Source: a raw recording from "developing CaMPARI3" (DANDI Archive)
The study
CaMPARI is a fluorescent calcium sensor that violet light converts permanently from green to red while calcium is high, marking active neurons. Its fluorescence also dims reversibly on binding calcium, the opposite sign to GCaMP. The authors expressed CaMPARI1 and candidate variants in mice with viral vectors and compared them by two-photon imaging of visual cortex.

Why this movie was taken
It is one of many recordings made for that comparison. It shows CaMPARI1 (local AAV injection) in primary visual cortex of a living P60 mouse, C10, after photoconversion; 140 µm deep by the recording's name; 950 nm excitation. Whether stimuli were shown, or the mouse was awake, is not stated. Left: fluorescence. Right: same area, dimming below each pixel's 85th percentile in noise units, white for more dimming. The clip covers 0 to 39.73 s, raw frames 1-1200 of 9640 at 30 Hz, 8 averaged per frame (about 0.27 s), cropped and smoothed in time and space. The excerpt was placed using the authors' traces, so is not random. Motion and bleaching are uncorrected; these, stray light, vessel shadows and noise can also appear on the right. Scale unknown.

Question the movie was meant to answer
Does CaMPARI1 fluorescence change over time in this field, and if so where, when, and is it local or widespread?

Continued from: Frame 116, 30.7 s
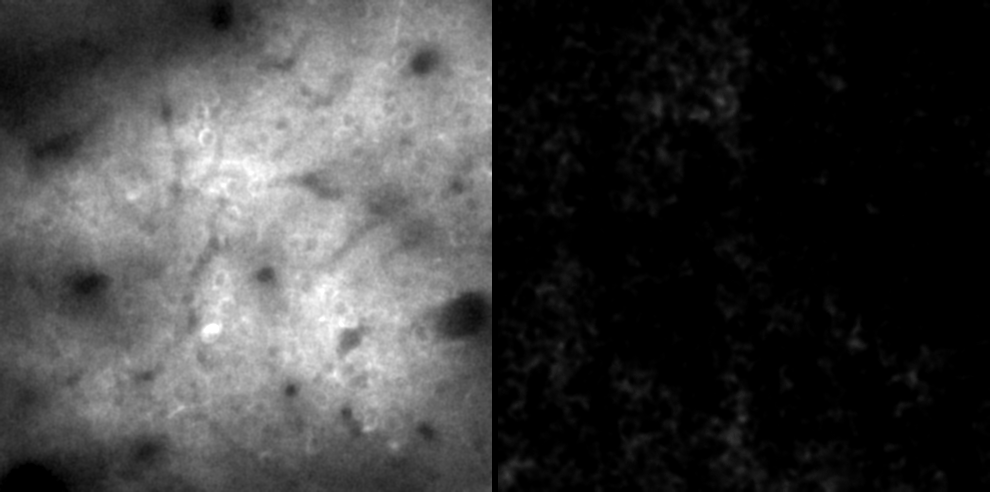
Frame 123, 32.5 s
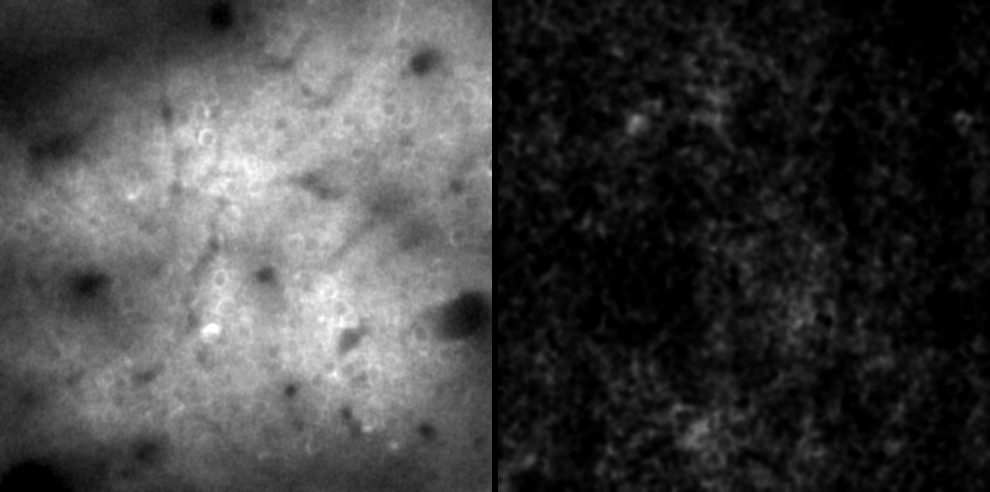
A third round of activity may be starting after a short quiet phase. Calcium appears low in most of the tissue to about 31.2 s, and the small focus beside the smaller vessel fades by then. From 31.5 s the central neuropil begins to dim, more steeply from 32.0 s, again sparing a tiny dark patch, while a second patch strengthens nearer the tissue edge. Neither outlines a clear soma, so summed neurite calcium or blood absorption could explain them; the rest of the field dims as well.

A ragged patch in the upper tissue appears by 32.0 s and condenses into a soma-sized spot by 32.5 s, probably a neuron starting to fire. A small ring-like site far across the field also shows at 32.0 s; it is the soma that dimmed at 26.7 s, so this is lingering or renewed calcium in the same cell.

Central dimming has now begun near 7, 19 and 32 s. Vasomotion near 0.1 Hz (PMC11023696) or repeated network input could space it so. However, in other recordings of this dataset the field-wide dimming falls at a similar phase of a 12 s cycle counted from the recording's start, which favours a timed input, probably visual. The large vessel is still narrow.

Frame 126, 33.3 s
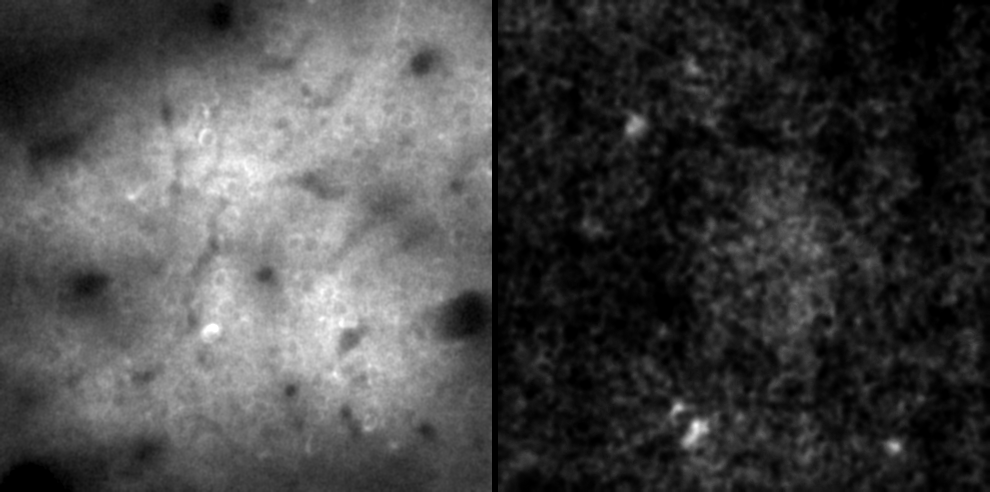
The third round is now under way, with several neurons probably firing as calcium-like dimming builds in the central neuropil. The patch nearer the tissue edge resolves from 32.8 s into a strongly dimmed elongated soma and a smaller focus beside it, both strengthening at 33.3 s. I had left this patch as neurite calcium or blood absorption, but active cells now fit better. The smaller focus is the site beside the thin bright process, which responded in both earlier rounds, so it is not just a dendrite of the new soma. Well away from them, the small bright cell body that dimmed near 11 and 24 s dims again from about 32.5 s, as expected if calcium entry outpaces clearance. Two cells have therefore answered all three rounds. The upper soma stays dimmed, whereas the faint ring across the field fades by about 33.1 s.

The central dimming spreads upward and deepens smoothly, still sparing small dark patches. The large vessel is only starting to widen, so it cannot account for the early part; summed neurite calcium gains some support, though smaller or more superficial vessels could contribute.

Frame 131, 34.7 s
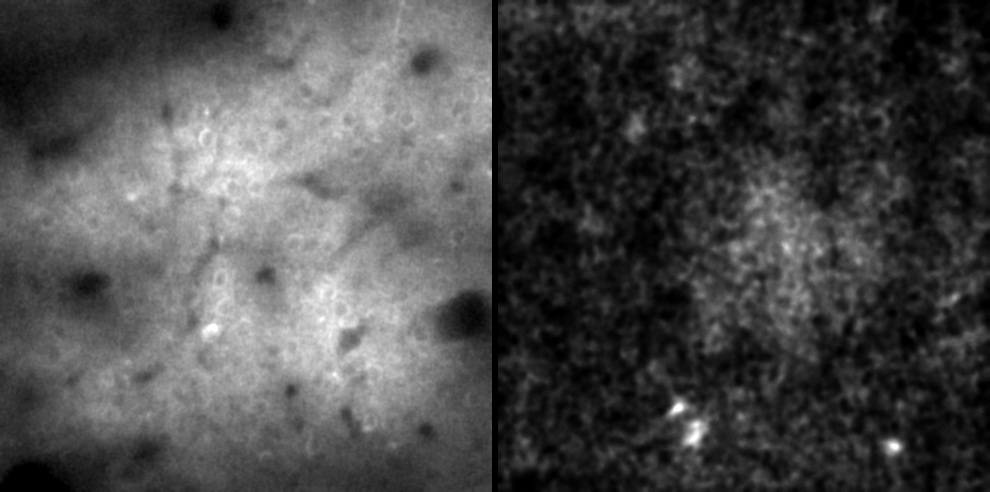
Neurons in the third round now diverge, and blood flow may be starting to respond to them. The elongated soma passes its peak near 33.9 s and slowly regains fluorescence, fitting calcium clearance as firing slows. The upper soma keeps most of its dimming to 34.7 s, and the small bright cell body goes on strengthening, by now over 10% below its neighbours, suggesting continued spiking. The focus beside the elongated soma also strengthens to 34.7 s as its partner weakens, again the behaviour of a separate cell.

The central dimming deepens steadily and gains a second lobe toward the large vessel, with a compact focus from 34.4 s. Summed neurite calcium fits this grain, though blood absorption remains possible. Streaks return along opposite borders of the large vessel from about 33.1 s and are clear by 34.4 s as its lumen widens. They trail the neuronal dimming by about a second, supporting neurovascular dilation. Somata keep their position and sharpness, so focus drift is not needed.

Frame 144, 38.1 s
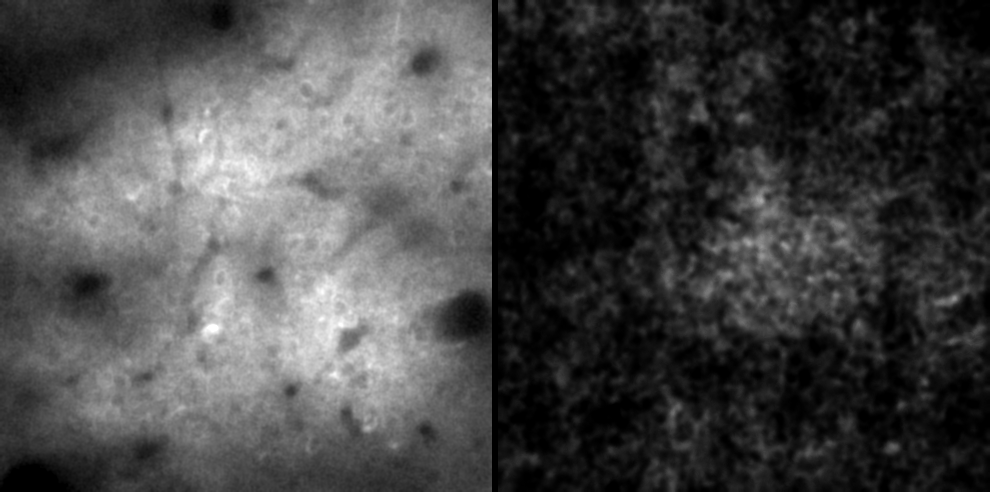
Calcium clearance ends the third round of firing cell by cell, while the slower tissue signals outlast it. The elongated soma recovers first: by 35.7 s its strong dimming thins to a faint ring around a weaker centre, as expected for cytoplasmic CaMPARI1 around a nucleus, and it is nearly gone by 37.6 s. The upper soma holds to about 36 s and has recovered by 37.6 s. The focus touching the elongated soma stays strong to 36.8 s, then loses about half its dimming within a second. The small bright cell body peaks at 36.0 s, about 15% below its neighbours, and is half recovered only near 37.9 s, fitting sustained spiking that stops and calcium that leaves the slow sensor gradually.

The central dimming peaks near 35.7 s, together with the strongest cell, loses its foci and weakens only modestly. The large vessel is widest last, near 37 s, about 6% above its narrowest, and its streaks persist, fainter, at 38.1 s. The shared peak leaves room for neuropil calcium, and the slow tail for a vascular contribution. Straight edges around the patch by 38.1 s suggest that a shared optical change also contributes.

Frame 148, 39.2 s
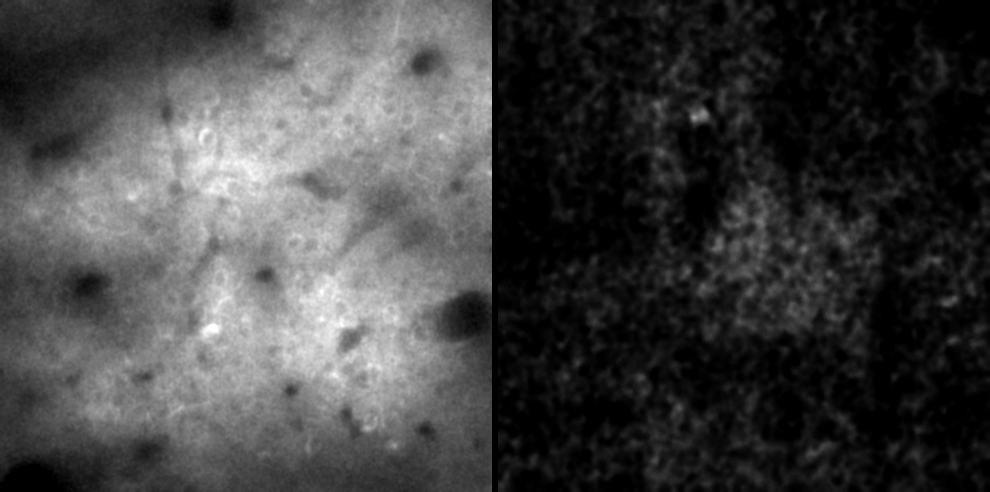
The third round is winding down, and the cortex is returning toward its low-calcium, bright level, though the central neuropil still keeps more than half of its dimming. It regains fluorescence steadily from 38.4 s, first around its upper margin and toward the large vessel, leaving a weaker core at 39.2 s. The streaks bordering that vessel also fade, the lower almost completely, as expected if the vessel is narrowing again. Calcium clearance from neurites may contribute, but the patch's straight side persists and much of the field brightens with it, so a shared change probably adds to the recovery.

One compact site goes the other way: next to the bright ring-shaped soma, a spot that was faint at 38.1 s strengthens steadily to 39.2 s, to about 8% below its neighbours, while its surroundings brighten. It is the same small bright body that dimmed from about 13 s. The ring beside it neither moves nor changes sharpness measurably, so calcium entering a small soma or process is now the better explanation, and a very local movement the weaker one. In both cases it dims as the rest of the tissue recovers, out of step with the rounds.

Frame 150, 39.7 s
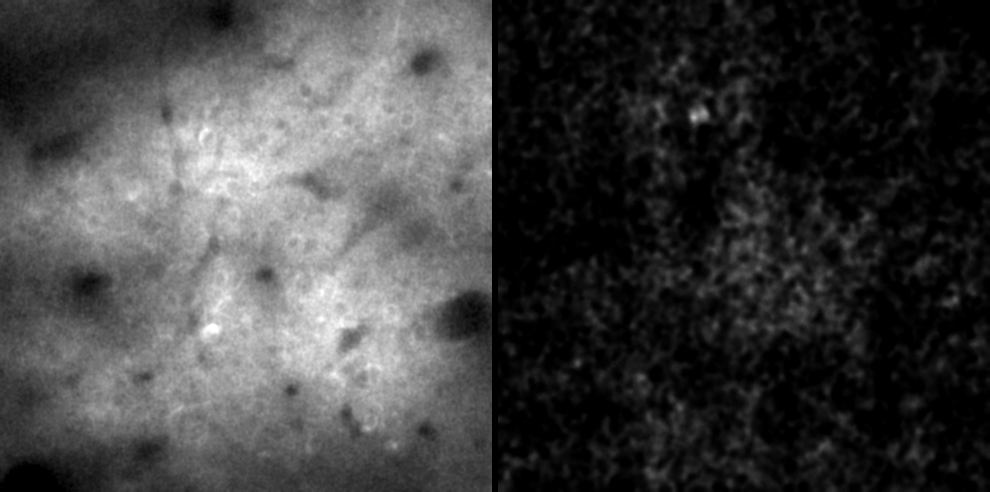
The third round keeps subsiding but has not ended as the clip does. The central neuropil regains fluorescence gradually through 39.5 to 39.7 s and is still about 5% below its bright level, roughly half of its peak dimming, and the wider field is only about half recovered. The patch's straight side is now blurred, so calcium clearance and a fading shared change could both contribute. The last trace along the large vessel's upper border also weakens, in line with the vessel narrowing.

The small spot next to the bright ring-shaped soma does not recover: it stays compact and two-lobed, slightly more dimmed than at 39.2 s. The ring beside it holds its position and sharpness, which favours sustained calcium in a small soma or process.

Across the clip, CaMPARI1 therefore shows reversible, local dimming, probably from individual neurons, several of which respond more than once, within slower, wider changes whose neuronal, vascular and optical parts this movie cannot separate.

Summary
Spiking admits calcium, CaMPARI1 binds it and dims, and calcium clearance with slow sensor release restores fluorescence. In V1 here, dimming appears in scattered soma-sized sites and in a slow change of the whole field. The bright ring-shaped soma dims alone from about 3.5 s and recovers by about 8 s. A first round recruits a tight group from about 5 s and further cells together near 8.5 s; the tissue is nearly bright by 14.7 s. A second round, from about 18 to 20 s, re-recruits several of the same sites. A new soma dims as a ring at 26.7 s and has mostly recovered by 30.7 s. A third round starts near 31.5 s, strengthens in single cells around 33 to 36 s and is about half recovered at 39.7 s. Each round dims the whole field by 4 to 5% and the central neuropil by about 9%, and the large vessel widens by about 5 to 6%. The local events probably reflect firing; the broad ones mix neuronal, vascular and optical causes that I cannot separate.

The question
Largely answered for where and when, not for cause. CaMPARI1 fluorescence changes reversibly in two forms. Local dimming of up to about 15% relative to neighbouring tissue is clear at 12.5 s in several compact sites, at 21.6 s in fewer, and most convincingly at 4.5 s and from 26.7 to 28.8 s, when single ring-shaped somata darkened while their surroundings did not. Their separate time courses, with almost no tissue shift or loss of sharpness, make single-neuron calcium the best explanation. Widespread dimming covers all the measured tissue, deepest in the mid-field neuropil, with minima near 11.5, 23.6 and 35.7 s. Hemodynamic occlusion is a serious alternative for it, since GFP also dims in V1 as vessels dilate (PMC12119086). Spikes were not recorded, and this non-random excerpt cannot show how often such changes occur.

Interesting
1. The same sites respond again. The site beside the thin bright process and the small bright cell body dim in all three rounds, and the isolated soma near the large vessel in the first two, at matching positions. Fairly sure, since the tissue barely moved. Other sites, such as the first ring and the spot beside it, fire out of step. Test: add a calcium-insensitive fluorophore and image longer.

2. The rounds recur about every 12 s, and in five other recordings from this dataset, over three animals in all, the field-wide dimming falls at a similar phase of a 12 s cycle counted from the recording's start, weakly in some. Free vasomotion should not align so; a timed visual stimulus probably could. A published CaMPARI1 protocol used 4 s gratings with 4 or 8 s of gray (PMC9871923), but none is stated here. Moderately sure of timing, less of cause. Test: check the stimulus log, and repeat in darkness.

3. Widening of the large vessel accompanies each round and begins about a second after the cells in the second and third, suggesting neurovascular dilation. Moderately sure: both borders dim and the lumen broadens without a shift. In the third round the field dims before the vessel widens much, so this vessel alone cannot explain it. Test: label plasma, measure several vessels and block spiking locally.

